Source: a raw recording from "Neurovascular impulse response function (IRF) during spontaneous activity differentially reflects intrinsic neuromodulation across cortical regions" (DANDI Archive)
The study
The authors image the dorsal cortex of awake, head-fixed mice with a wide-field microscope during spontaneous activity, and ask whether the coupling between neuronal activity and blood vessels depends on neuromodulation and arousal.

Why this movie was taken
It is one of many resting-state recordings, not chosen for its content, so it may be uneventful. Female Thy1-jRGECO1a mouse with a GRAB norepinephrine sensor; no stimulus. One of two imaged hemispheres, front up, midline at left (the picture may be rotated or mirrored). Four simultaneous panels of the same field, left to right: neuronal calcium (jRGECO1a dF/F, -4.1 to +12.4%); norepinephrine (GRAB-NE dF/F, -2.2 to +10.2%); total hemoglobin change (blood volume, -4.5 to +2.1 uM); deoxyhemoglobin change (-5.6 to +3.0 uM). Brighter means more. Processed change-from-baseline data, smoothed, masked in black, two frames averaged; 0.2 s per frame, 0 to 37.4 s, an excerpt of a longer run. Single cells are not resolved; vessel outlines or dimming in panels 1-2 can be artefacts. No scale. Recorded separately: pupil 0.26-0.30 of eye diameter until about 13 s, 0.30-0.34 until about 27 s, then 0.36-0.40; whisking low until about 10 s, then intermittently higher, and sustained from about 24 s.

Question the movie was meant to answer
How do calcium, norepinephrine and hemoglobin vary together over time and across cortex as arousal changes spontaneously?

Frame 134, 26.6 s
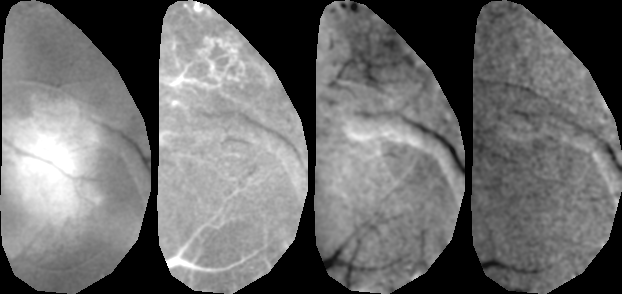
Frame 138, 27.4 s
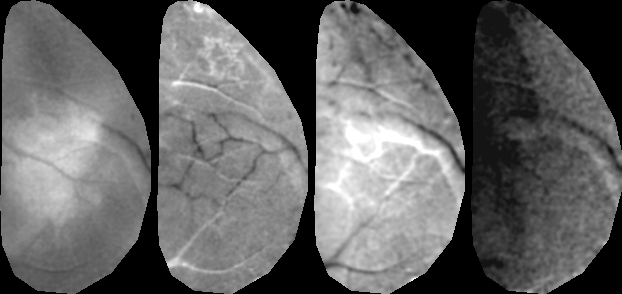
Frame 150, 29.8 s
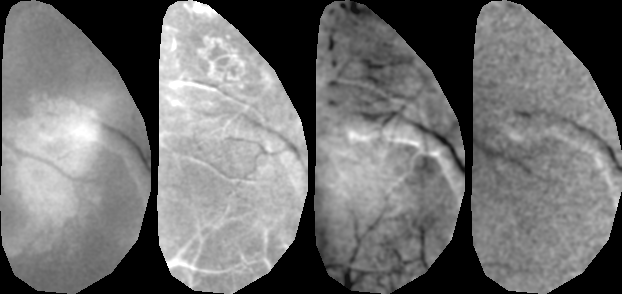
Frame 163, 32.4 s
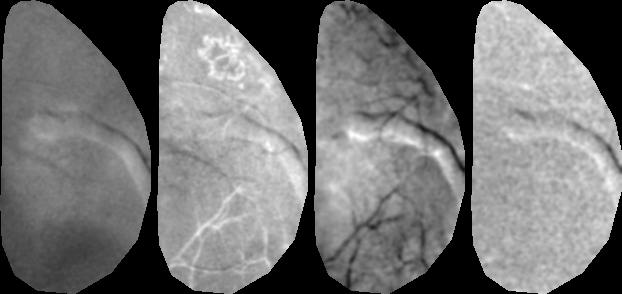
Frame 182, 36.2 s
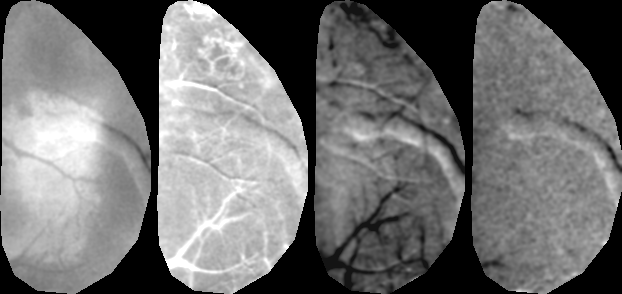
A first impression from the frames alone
The vascular response shrinks over successive bursts although the strongest neuronal burst is not the first. Frames: the 25-27 s burst is followed at 27.4-28.8 s by very strong central filling. The 30.8 s burst is at least as strong over the whole territory, but is followed at 31.4-32.0 s by only a moderate rise in blood volume. The 36.2 s burst has produced a weaker rise still when the movie ends. GRAB-NE is higher in the later episodes. Inference: neurovascular gain may fall within seconds as norepinephrine and constriction build up. Alternatives are arterioles still recovering from the first dilation, a falling systemic baseline, a shorter second burst, or saturation of the displayed calcium. The third response is cut off by the end of the movie.

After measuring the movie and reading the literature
Later blood responses smaller, partly from field-wide fall
In one mouse becoming aroused, blood volume over an active cortical area peaked lower after each of three bursts of nerve activity; blood volume falling across the imaged hemisphere accounts for about half or more of the first drop in that area, and whether the local response itself also weakened is not settled.

The deciding test came out mixed: a fixed kernel with a global term does not cleanly predict all three responses, so falling local gain is not excluded. Nor is it shown.

In one mouse becoming aroused, medial-central cortex fired three bursts in twelve seconds. Blood volume there peaked at +1.5, +0.2 and -0.3 uM, although the second burst had the highest calcium peak. That decline in level is seen, and it persists in pixels that never saturate. The third rise, however, is not weaker than the second (1.3 versus 1.1 uM) and is cut off, and the first burst lasts longest.

Blood volume away from the active area fell as well. Subtracting it leaves local peaks of 2.1, 1.8 and 1.9 uM. Depending on which surround is used, it accounts for about 50-95% of the fall from burst 1 to burst 2 in the main region, and the second local peak is still lower in 14 of 16 ROI choices.

Trained on the first 29.6 s, calcium plus surround blood volume beats calcium alone in 16 of 16 choices, and in 273 of 280 blocks of five other movies. Yet it over-predicts burst 2 in 15 of 16 choices and burst 3 in 14 of 16, with held-out R2 from -0.75 to 0.84. A purely subtractive version errs the other way for burst 3. The size and even direction of any gain change thus depends on how the global term is modelled.

What could cause a leftover weakening? Gain-by-norepinephrine and gain-by-dilation-history terms are negative in 16 of 16 choices, but none passes circular-shift surrogates at 5%, and gain is not monotonic with norepinephrine. Other movies disagree in sign: 3 of 5 negative, 1 positive, 1 null. Recent dilation, a supralinear response to the long burst, and norepinephrine cannot be separated here. In four other movies successive bursts gave a lower peak in only 25 of 93 block pairs, a weak negative because the detector mostly missed this sequence in the main movie.

Processing matters. Clipping is excluded as the cause, but the excerpt truncates burst 3 and leaves one sequence. Frame averaging (0.2 s) is short against these seconds-long changes. The norepinephrine signal mirrors blood volume at zero lag and dips over dilating tissue, so imperfect hemoglobin correction may contribute. Noradrenergic constriction as the cause of the field-wide fall is inference.

The dataset's abstract already reports failure of calcium-only coupling at high arousal and its repair by norepinephrine; a pupil-linked global component is in PMC4922613. What would be new, burst-to-burst loss of local gain, remains a lead.

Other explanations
(a) Local gain falls with NE: about 15%. For: fitted gain falls from burst 1 to burst 3 in 16 of 16 choices and from the 11-15 s burst (lowest NE) to burst 3 (highest NE) in 13 of 16; the gain x NE term is negative in 16 of 16 (-0.02 to -0.14); 3 of 5 other movies mostly negative. Against: no term is below the 16th percentile of circular shifts; in the main choice the early and last gains are equal (0.177, 0.173); gain is not monotonic with NE (0.177, 0.213, 0.155, 0.173); the x pupil term is mixed in sign; opposite sign in other2. The shift test has little power on 37 s.
(b) Arterioles not recovered from the first dilation: about 25% as a contributor. For: the gain x dilation-history term is negative in 16 of 16 (-0.11 to -0.26). Against: 5th-16th percentile of surrogates; a single sequence.
(c) Supralinear response to the long first burst: cannot be separated from (b). In-sample residuals are positive for burst 1 in 16 of 16 and negative for burst 2 in 15 of 16.
(d) Saturation as the cause: rejected by the unsaturated-pixel test.
(e) NE-HbT optical cross-talk: NE and HbT anticorrelate at -0.80 at zero lag (-0.75 high-passed) and NE dips where HbT peaks, so all NE-based tests, for or against, are weakened.

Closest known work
Nearest: DANDI record 001211 (opened), same data: calcium-only prediction fails at high arousal and adding NE repairs it. What is left: burst-to-burst local gain within seconds, which this clip does not establish.
PMC4922613 (opened, passages): awake-mouse hemodynamics as local plus global, the global part correlated with pupil. Same decomposition; differs in visual stimuli and no NE sensor in what I read.
PMC9235295 (opened, passages): filtered firing predicts fUSI; residuals shared across the slice and attributed to global movement and vascular effects. No NE.
PMC10923894 (opened, passages): noradrenergic manipulation both enhances and attenuates functional hyperemia; discusses global NE constriction redistributing blood. Two-photon, whisker stimulation.
PMC11209646 (opened, passages): discusses NE-linked constriction with arousal; voltage imaging.
PMC3519408: not open, known only as cited in a check.

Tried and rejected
Calcium-only kernel: R2 0.23; held out -2.9 to -5.9. Calcium + NE kernels: R2 0.71-0.75; held out 0.62 (lateral NE) and -0.08 (frontal NE). Purely subtractive local model (centre minus surround, both signals): R2 0.85 in sample, but held out it under-predicts burst 3 (1.33 vs 1.88 uM; R2 -4.29), the opposite error from falling gain. Saturation: rejected. Corrected from my first draft: I had said that gain does not follow NE from the main ROI alone and had not reported that it falls in 13 of 16 choices; I had said no other excerpt held a matched sequence before searching. Tests that could not be run: alpha-adrenergic blockade, two-photon arteriole diameter, the complete run and all mice, blood pressure, breathing, unclipped raw data.

